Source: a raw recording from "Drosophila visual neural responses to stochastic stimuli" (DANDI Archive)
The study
The authors image the motion-detection circuit in the optic lobe of living fruit flies during visual stimulation. They alter ion channel expression in single cell types to ask how the timing of excitatory and inhibitory inputs relates to the speed tuning of the direction-selective T4 (light-edge) and T5 (dark-edge) cells. T4 receives excitation from Mi1 and Tm3 and inhibition from Mi4 and CT1.

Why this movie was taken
It is one of many recordings across genotypes, not chosen for what it shows. By its label (T4T5_GC6f_Mi1), this female is a genetic control with the Mi1 driver and no manipulation. T4 and T5 express GCaMP6f (brighter when calcium rises); two-photon excitation 930 nm. Left: fluorescence, fixed contrast. Right: dF/F against each pixel's 25th percentile in this clip, -37% (black) to +435.5% (white), dim pixels damped. 0 to 59.69 s, 195 frames, each averaging 4 raw frames (about 0.31 s, assuming 13 Hz; a header says 3 Hz, taken as an error). Only raw frames 1-780 of 11199. Stimulus content and timing are not stored, and scale is unknown. Stored frames appear motion-corrected; black margins and jumps can remain, and 7 raw frames were moved back. Stripes or uniform flicker are probably stray stimulus light. Orientation may be rotated or mirrored.

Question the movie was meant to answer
Does calcium signal in T4 and T5 cells of this control fly change during the clip, and if so where and when?

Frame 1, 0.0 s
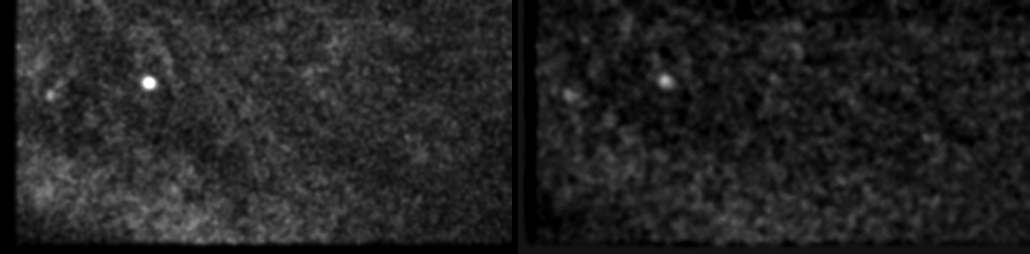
T4 and T5 cells are the fly's first strongly direction-selective neurons, and this movie follows calcium in them through GCaMP6f. T4 dendrites in the medulla compare fast excitation from Mi1 and Tm3 with spatially offset, GABAergic inhibition from Mi4 and CT1, so light edges moving one way depolarize the cell most. T5 does the equivalent for dark edges in the lobula. Both send axons to the lobula plate, where terminals sort into four layers by preferred direction. Depolarization opens voltage-gated calcium channels, so GCaMP6f reports activity with a lag and a decay of some hundreds of milliseconds. The study alters the timing of the inputs to see how speed tuning shifts; this control shows the circuit with its normal channels.

At the start most of the neuropil sits near its resting calcium level: dF/F is low and patchy, with no layer or column standing out. The broad band of stronger fluorescence along one margin has only weak dF/F, so it probably reflects denser GCaMP-filled neurites more than activity. One compact spot, and a fainter one nearby, lie above their own baselines. They could be active terminals or varicosities, but one frame cannot establish that, nor which neuropil this is.

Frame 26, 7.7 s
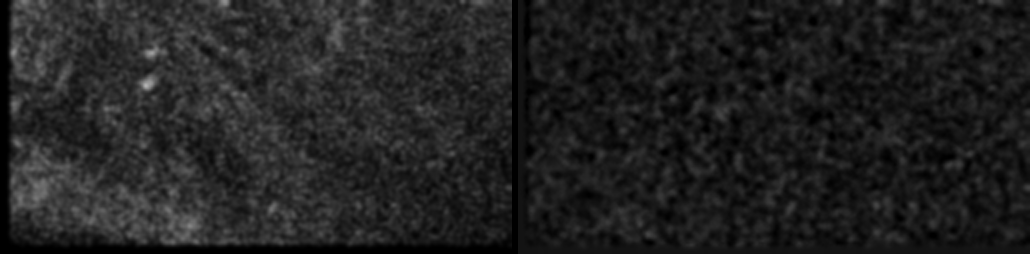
T4 and T5 show no clear calcium response in this interval; the slow changes look more like the tissue settling through the focal plane. The compact spot fades over about five seconds, much longer than the decay of a single GCaMP6f transient. As it dims, a second spot emerges beside it from about 2.5 s, and by 6.5 s the two are similarly faint. A thin process passing near the first spot shows at 1.2 s and is then lost, while oblique fibres, probably bundled T4/T5 neurites, come into view across the neighbouring neuropil. Structures replacing one another like this, with the margin of the recording also shifting, suggest a changing optical section, although a slow fall in calcium in the first spot cannot be excluded.

The earlier idea that the spots are active terminals is therefore weaker. By 7.7 s dF/F is low and featureless, so no layer or column is responding together, and no motion response can be identified.

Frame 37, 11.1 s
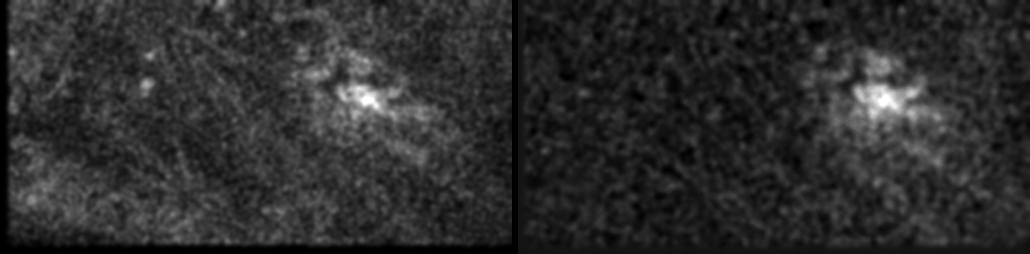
A group of T4 and/or T5 processes has now fired together, giving the first convincing calcium response of the clip, and it is already moving. The neuropil stays at baseline through 10.5 s. At 10.8 s a compact patch brightens at the side farthest from the two small spots, and by 11.1 s GCaMP6f fluorescence has risen more than fivefold in a lobed patch nearer the spots, while the first site dims to a weaker oblique extension. Onsets this fast fit depolarization opening voltage-gated calcium channels. A focal shift is unlikely to explain them, because the two small spots hardly change, and stray stimulus light would not respect such an irregular outline.

The patch is too broad and lobed for one varicosity, so several neighbouring cells' arbors probably contribute. Because the optic lobe is retinotopic, a moving edge crossing the visual field would recruit neighbours in turn like this. Two other control flies of the study also start a travelling response at about 11 s in their recordings, so a programmed stimulus is much likelier than spontaneous activity. Neither T4 versus T5 nor the layer can be assigned.

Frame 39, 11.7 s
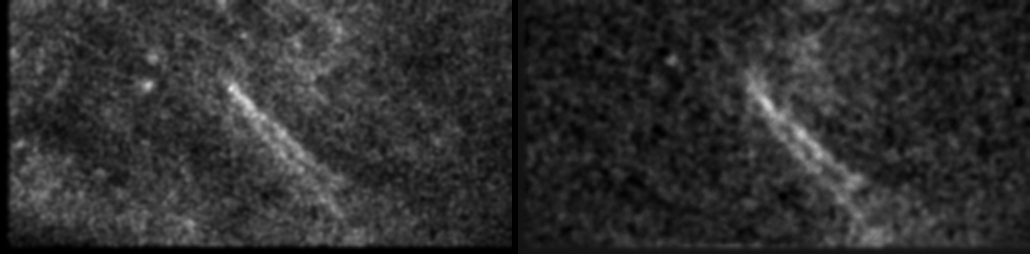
Calcium activity is passing from one set of T4 and/or T5 processes to the next, not fading evenly within one. By 11.4 s the first core has dimmed, neighbouring lobes have brightened into a larger patch, and a thin oblique neurite has lit up beside it. By 11.7 s the patch has fallen to about a third of its peak rise, and two roughly parallel strands are raised along almost the same course, probably because a neighbouring neurite has joined in. The patch is close to baseline at 12.0 s.

Known T4/T5 anatomy suggests that the lobes are dendritic or terminal arbors and the strands are axons linking neuropils, but no continuity between them is visible. A moving edge recruiting retinotopic neighbours would produce such a sequence.

The patch loses most of its signal within about 0.3 s, quick for GCaMP6f. Even so, the two spots stay put and the resting texture of the inactive tissue is unchanged, so the optical section has probably held its depth and the excitation has simply moved on.

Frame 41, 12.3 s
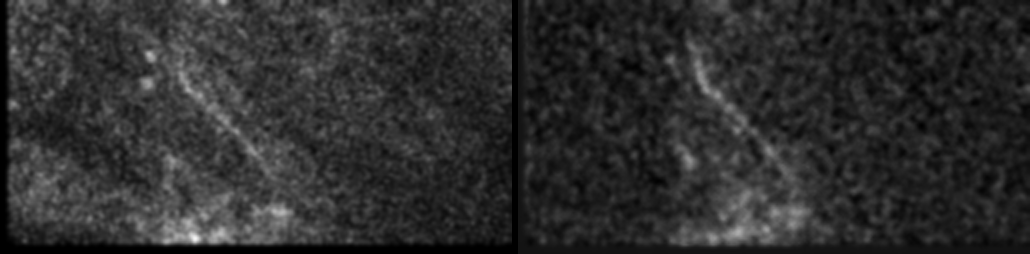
T4 and/or T5 activity keeps moving to new neighbours, shifting sideways from one parallel neurite to the next. By 12.0 s the bright pair has given way to a thin strand nearer the two small spots, with a fainter one beside it. By 12.3 s the thin strand persists, dimmer, while the neuropil at its far end has brightened over a broad, irregular patch that extends further in the same direction.

Retinotopically ordered cells crossed by a moving edge would light up in such a sequence, and its consistent direction makes that explanation stronger. The patch probably contains arbors of several cells, with the strands as their axons, although the strand fades before reaching it.

The two spots barely move and stay in view, so sideways drift cannot explain the shift. A tilted optical section sweeping through the bundle would also alter the resting fibres around it, yet the inactive tissue keeps its texture throughout, so calcium moving between cells is the better reading.

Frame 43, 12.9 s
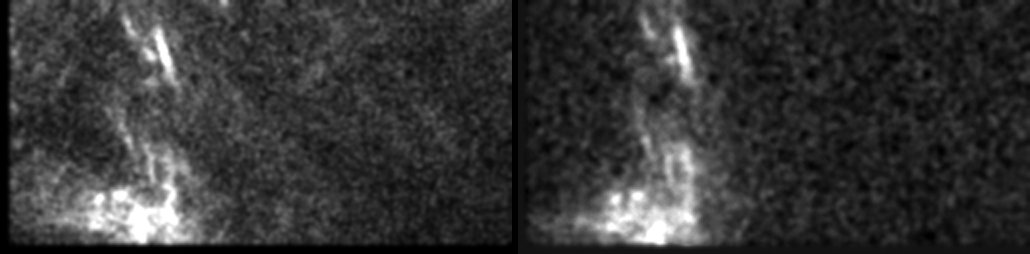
The travelling T4 and/or T5 response has reached its strongest point so far, with more neighbouring cells active together. By 12.6 s the earlier thin strand is lost, while the neuropil beyond it brightens sharply, as do a kinked branch leading into it and a short neurite beside the two small spots. By 12.9 s that neurite persists, another appears across the spots from it, and the neuropil response spreads further in the same direction. The opposite half of the field stays at baseline.

Fine branches and bright puncta now stand out within the patch, probably arbors with varicosities or terminals from several cells. The short neurites may be their axons crossing the optical section, but a gap separates them from the arbors.

The continued one-way advance fits a moving edge recruiting retinotopic neighbours. The growing, sustained patch supports real calcium entry, yet the kinked branch gives way to parallel branches within 0.3 s, so some change of depth may still contribute.

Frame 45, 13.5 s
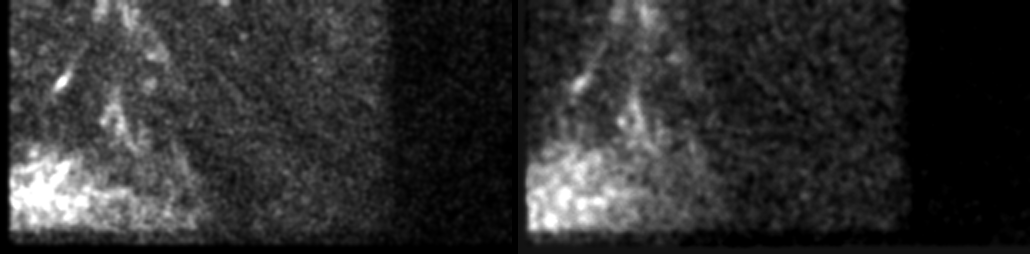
The wave of T4 and/or T5 activity keeps advancing the same way and has reached the edge of the recording, so cells beyond it may be active unseen. By 13.2 s the bright neuropil response has spread to that edge and widened, and by 13.5 s its core lies there. The first-active side does not go dark at once but sinks to a diffuse glow over about 0.6 s, as expected if calcium is being cleared and GCaMP6f is releasing it.

The neurites follow the same order. The pair beside the two small spots dims, a strand nearer the neuropil peaks at 13.2 s, then loosens into a beaded fork as a new short neurite lights up further ahead.

A wide blank margin at 13.5 s shows a large motion-correction jump, yet the two spots hold their places, so misalignment does not explain the advance. Any accompanying depth change could still account for the fork. A moving edge crossing retinotopic neighbours remains the likeliest cause, though unproven without stimulus timing.

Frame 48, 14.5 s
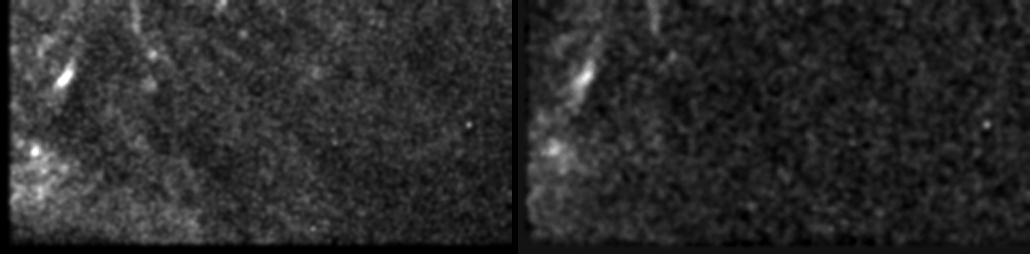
The T4 and/or T5 response is now ending in this part of the neuropil, probably because the excitation has passed these cells and their calcium is being cleared. The arbors fall step by step from strong activity at 13.5 s to near baseline at 14.5 s. The side activated earlier darkens first, and a small glow with one bright punctum, perhaps a terminal or varicosity, persists on the leading side.

The leading short neurite behaves differently: it brightens at 13.8 s while the arbors are already dimming, stays high at 14.2 s, then weakens. A fainter neurite further ahead appears at 14.2 s. Both probably belong to cells recruited later, whose arbors may lie outside the recording. The fork spreads into a hazy loop and vanishes.

The graded decline suits calcium clearance and GCaMP6f decay. The leading neurite, punctum and two small spots hold their places as the blank margin disappears, which argues against sideways drift, though depth changes could explain the fork's loss.

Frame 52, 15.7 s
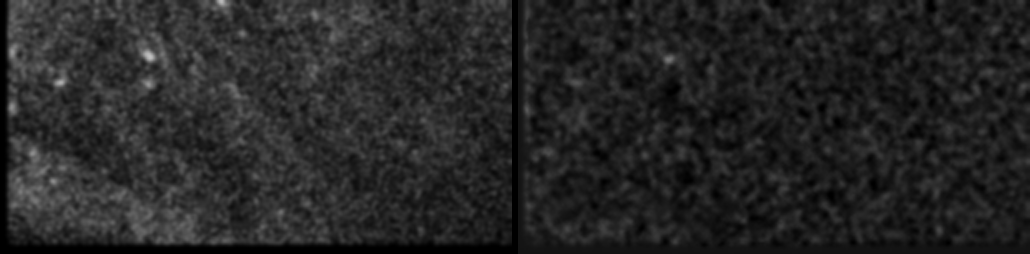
T4 and/or T5 cells here have returned to rest, closing a response of about four to five seconds that began near 11 s. The leading neurite loses its signal over about 0.6 s, dimming and broadening at 14.8 s, faint at 15.1 s and indistinct by 15.4 s. The last bright punctum and surrounding arbor fade almost in parallel. This rate suits calcium extrusion and buffering plus GCaMP6f decay once excitation stops.

One short neurite beside the two small spots breaks the order: it lies behind the leading one yet stays raised through 15.1 s. It may belong to a cell driven later or longer, or have drifted into focus, so the one-way sequence is not perfect.

The dense neuropil keeps its resting fluorescence while its dF/F is flat, so lost calcium signal, rather than wholesale loss of focus, best explains the ending. A compact spot remains near the leading neurite's former course, perhaps a resting process cut crosswise. No new cells are clearly recruited.

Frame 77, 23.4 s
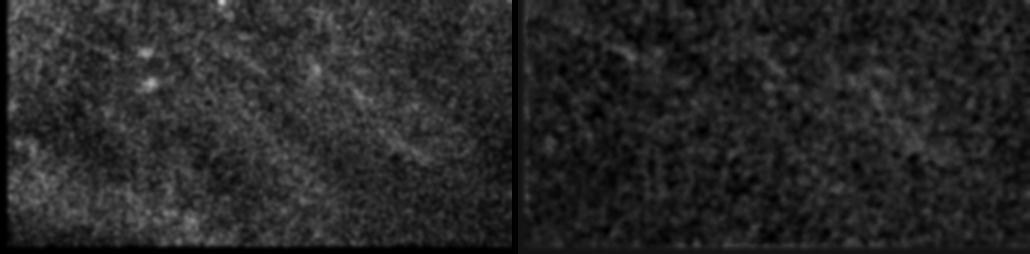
T4 and T5 cells rest for several seconds and then begin a second, weaker travelling response. At 16.9 s a short process beside the upper of the two small spots is faintly raised, but it is lost by 18.2 s, and dF/F then remains flat through 22.2 s. The cells were probably receiving too little net excitation to open many calcium channels, whether the stimulus had paused or lay outside their receptive fields.

At 22.5 s a small patch brightens at the recording's edge, on the side farthest from the spots, where the first response also began. By 22.8 s a second patch nearer the spots has joined it, and by 23.1 s that one is a hollow, looped cluster, probably arbors of a few neighbouring cells. By 23.4 s the cluster has given way to roughly parallel oblique neurites, including a long one with a weak, diffuse dF/F rise around it.

This stepwise advance repeats the direction of the first response at well under half its strength. Two other control flies also show a travelling response from about 22.5-23 s, which makes a moving stimulus much likelier than fibres drifting through focus.

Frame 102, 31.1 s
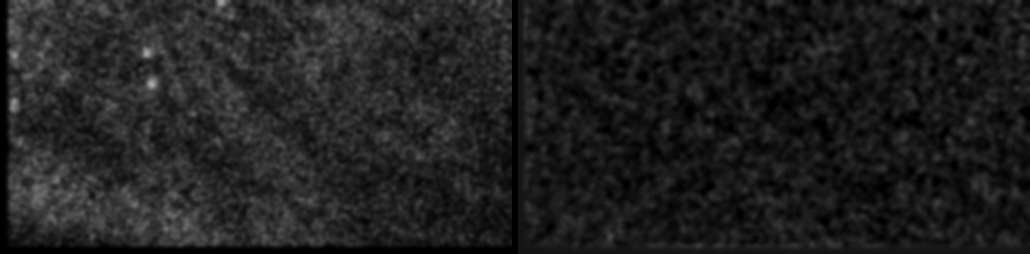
T4 and T5 cells carry the second, weaker response on toward the dense neuropil, then return to rest by about 25.5 s and stay there through 31.1 s. At 23.7 s a neurite and a small cluster nearer the two spots are raised. By 24.0 s a beaded strand lights up along the course that was active at 11.7 s, probably the same axon bundle, with dF/F near 200%, less than half the first response's peak. It fades to a hazy band by 24.3 s, and by 24.9-25.2 s short neurites leading into the dense neuropil are faintly raised.

The order matches the first response: far arbors, oblique axons, then the dense neuropil. A drifting section would alter the resting fibres, but these keep their texture, so a weak calcium response passing between retinotopic neighbours is the better explanation. A stimulus that suits these cells less well, perhaps of the other edge polarity or a different direction, would recruit them weakly.

The following five seconds of flat dF/F, with the dense neuropil and both spots still visible, suggest that net excitation is again too small to raise calcium detectably.

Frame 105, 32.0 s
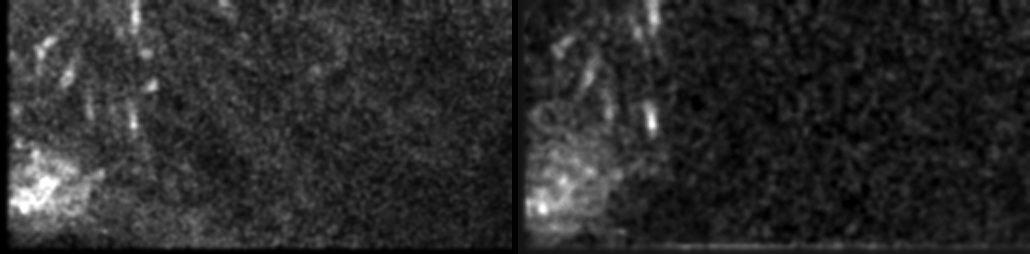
T4 and/or T5 cells fire together again after about six quiet seconds, so this circuit can be driven repeatedly, with rest between episodes. They are still at baseline at 31.4 s. By 31.7 s a short oblique neurite near the recording's margin lights up, with a weaker one beside it, on the side where the first response ended. By 32.0 s that first neurite has dimmed, others nearer the two small spots are raised, and the part of the dense neuropil beside the same margin has brightened several-fold, with puncta that may be terminals or varicosities. The rest of the field stays flat.

This is the reverse of the earlier order, which began in the opposite half of the field. Retinotopic neighbours crossed by an edge moving the other way would light up like this. The first neurite precedes the patch, so it may belong to cells whose arbors lie outside this section. The two brightest segments beside the spots are nearly in line and may be one axon or two.

The broad patch favours calcium entry, although a small depth change could affect which thin neurites appear.

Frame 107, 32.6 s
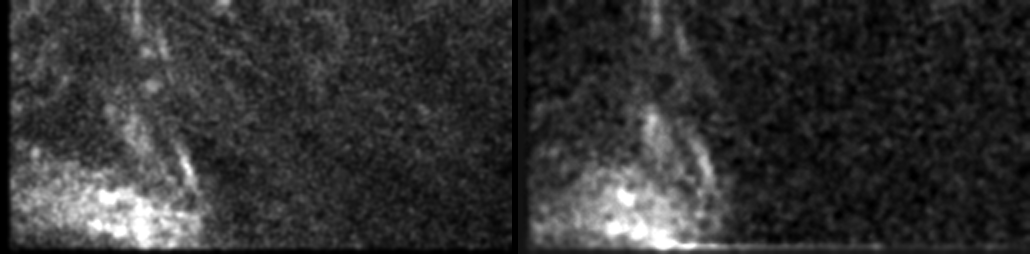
The T4 and/or T5 response is advancing across neighbouring cells again, but in the opposite direction to the earlier responses. By 32.3 s the active arbors have spread along the dense neuropil, away from the margin where they began, and by 32.6 s their brightest puncta lie further ahead, while the first-active side sinks to a diffuse glow, as expected if calcium there is being cleared. The rest of the field stays at baseline.

The neurites keep pace. The two segments nearly in line beside the small spots brighten together at 32.3 s and dim together by 32.6 s, as another roughly aligned pair appears further ahead. This shared timing makes one axon per pair more plausible, although co-activated neighbours would look similar.

The pattern at 32.6 s closely resembles that at 13.2 s, so the same tissue is being crossed in reverse. Each T4 or T5 subtype prefers one of four directions (PMC7069908), so a different subtype has probably been recruited here, through arbors too closely mixed to separate at this resolution. Both spots hold their places, so sideways drift is not the cause.

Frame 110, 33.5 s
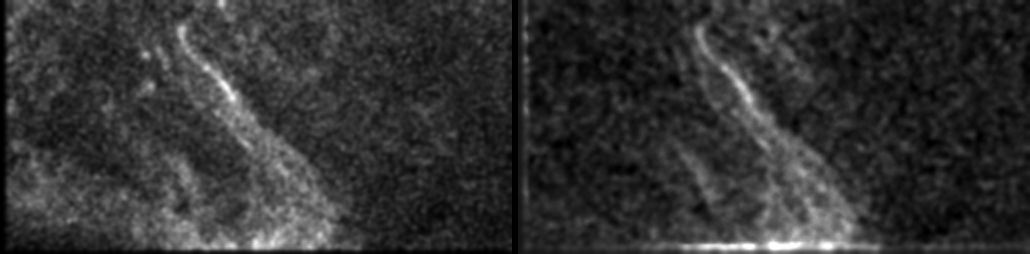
T4 and/or T5 activity keeps passing to neighbouring cells ahead, and the first-recruited cells are already returning to rest. By 32.9 s the active arbors have concentrated further along the dense neuropil, while the neurite leading into them peaks; it then fades to a trace by 33.5 s as the arbors behind it approach baseline, as expected from calcium clearance and GCaMP6f decay.

A new set of neurites takes over. Short segments beside the two small spots brighten at 32.9 s. By 33.2 s a long, curved process and a fainter parallel one run from there toward the neuropil, and by 33.5 s the long one has dimmed and merges into a fan of fine fibres reaching the recording's edge. This near-continuous course supports the earlier guess that the strands are axons linked to active arbors, although several cells may overlap.

The spots stay put, so sideways drift does not explain the advance, but a tilting optical section could help expose such a long stretch. The very bright line at the recording's edge is probably partly a motion-correction artefact.

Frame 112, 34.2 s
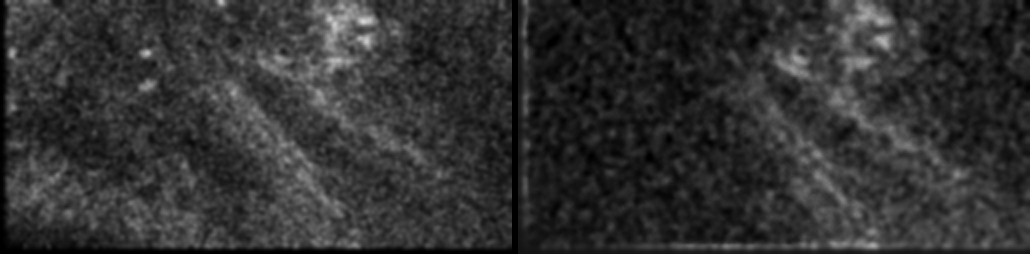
T4 and/or T5 activity has moved to the next neighbours ahead and reached the far region that opened the first response. The long curved axon loses its strong signal by 33.8 s, leaving a fainter parallel pair, while the fan of fibres sinks to a diffuse glow and then a trace by 34.2 s, as expected from calcium clearance and GCaMP6f decay. A short neurite further ahead brightens at 33.8 s and stays raised.

By 34.2 s a punctate patch appears beyond that neurite, in tissue that was among the first to fire near 11 s, with a beaded strand running obliquely away from it. The puncta could be terminals or varicosities, and the strand an axon linking them to arbors elsewhere, so one cell group may now be visible along more of its length.

The advance therefore crosses the same ground as before in the opposite order, as expected of retinotopic neighbours met by an edge moving the other way. The two small spots hold their places and the inactive tissue keeps its resting texture, so a change of depth is an unlikely cause of the patch.

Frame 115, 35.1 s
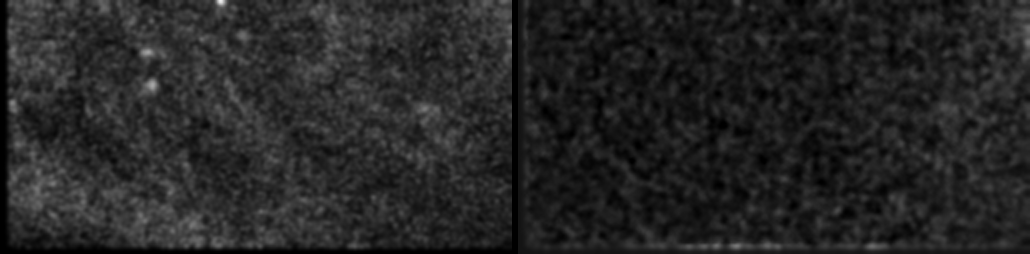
The second T4 and/or T5 response peaks in the newly recruited group, then leaves these cells almost silent, about 3.5 s after it began. By 34.5 s the punctate patch has brightened and extended further in the direction of advance, forming a chain of puncta that leads down to a very bright short neurite, with a fainter strand continuing obliquely beyond it. This arrangement strengthens the guess that an axon is linked to terminals or arbors here, though several cells may overlap. The parallel strands behind are already lost.

By 34.8 s only a diffuse glow and a few puncta remain, some further ahead near the recording's edge, and by 35.1 s dF/F is flat apart from a trace at that edge. Excitation has probably moved past these cells, letting calcium clear.

The patch's growth favours calcium entry over a purely focal effect. However, the brightest neurite vanishes within 0.3 s as the lower small spot sharpens, so a depth change may hasten the apparent ending.

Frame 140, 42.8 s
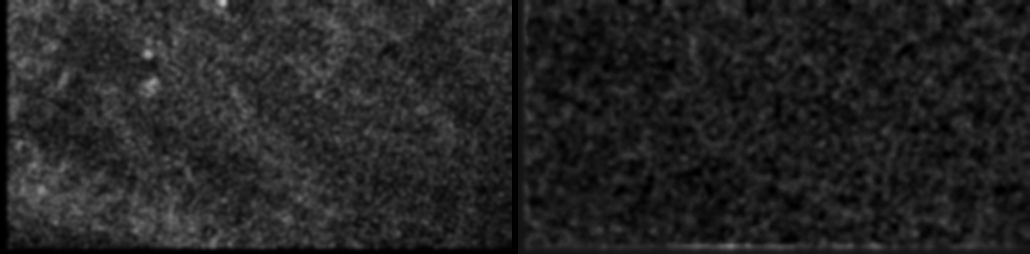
T4 and T5 cells return fully to rest and stay there, so this strong response, like the earlier ones, was a discrete episode followed by several seconds of quiet. The last trace of raised calcium at the recording's edge is gone by 36.3 s, as expected from calcium clearance and GCaMP6f decay, and dF/F then shows no recruited arbor or neurite through 42.8 s. The cells are probably receiving too little net excitation to open many calcium channels, whether the stimulus is absent, outside their receptive fields or ineffective for them.

The oblique neurite bundle, dense neuropil and both small spots remain visible by resting fluorescence, so the silence is not a general loss of focus. The fibres become slightly clearer or hazier, and the lower spot broadens by 42.8 s, yet dF/F stays flat. Small focal changes therefore do not by themselves produce several-fold signals, which favours real calcium entry in the strong episodes, although larger depth changes remain possible.

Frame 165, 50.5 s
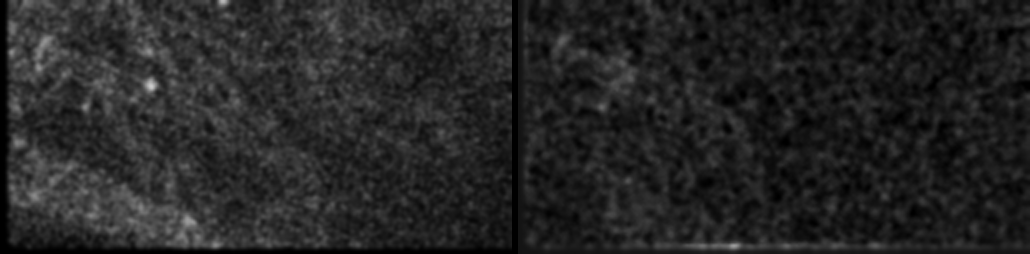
T4 and T5 cells give another brief travelling response, this time mostly along their neurites. dF/F is flat through 45.2 s. A weak rise starts at the end of the dense neuropil at 45.5 s and peaks at 45.8 s, when one straight oblique neurite beside the two small spots lights up. That neurite brightens further at 46.2 s, to about fivefold its resting level. By 46.5 s it has dimmed and parallel strands across the spots and further along the bundle are raised; by 46.8-47.1 s activity has reached more distal segments and a compact patch at the far corner of the recording.

The signal moves toward the same far side as the response at 32-35 s, but its strands lie at a shallower angle and the dense neuropil barely responds. A different set of cells has probably been driven, perhaps another subtype or edge polarity. Two other control flies also respond at about 45.5-47 s, which favours a stimulus.

After a near-return to rest at 47.7 s, strands beside the spots are weakly raised again from 48.0 to 49.5 s, and a faint branched glow appears at 50.5 s. The upper spot dims and the lower brightens meanwhile, so these weaker signals could be calcium or a slight focal change.

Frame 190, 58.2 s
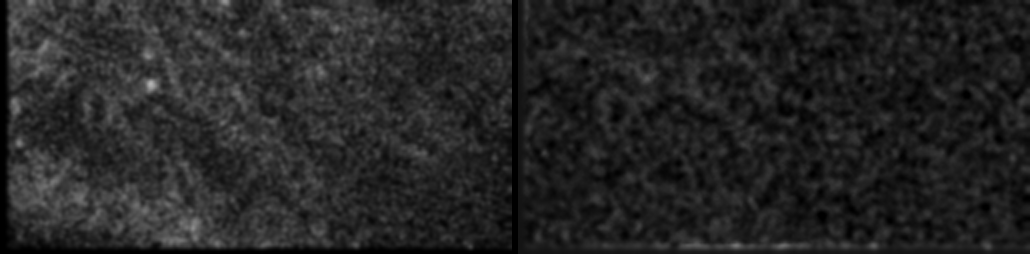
T4 and T5 cells stay near rest in this interval, with only weak signals along a few neurites and no travelling response. At 51.1 s a small cluster of short, radiating processes beside the two small spots is faintly raised, and it fades by 51.7 s to an oblique strand. By 52.9 s this has become a roughly parallel pair reaching the lower spot, and by 54.2 s the raised stretch lies slightly further along the bundle. dF/F is then essentially flat from 55.7 s through 58.2 s, and the dense neuropil never joins in.

Weak axonal calcium, perhaps from cells whose arbors lie outside this section, could do this. So could fibres drifting through focus, since the clarity of the upper spot keeps varying. The signal keeps nearly the same place for several seconds, unlike the earlier responses, which crossed the field within three to four seconds.

Most T4 and T5 cells here are therefore probably receiving too little net excitation to raise calcium detectably, as in the earlier quiet intervals, because the stimulus is paused, elsewhere or ineffective for them.

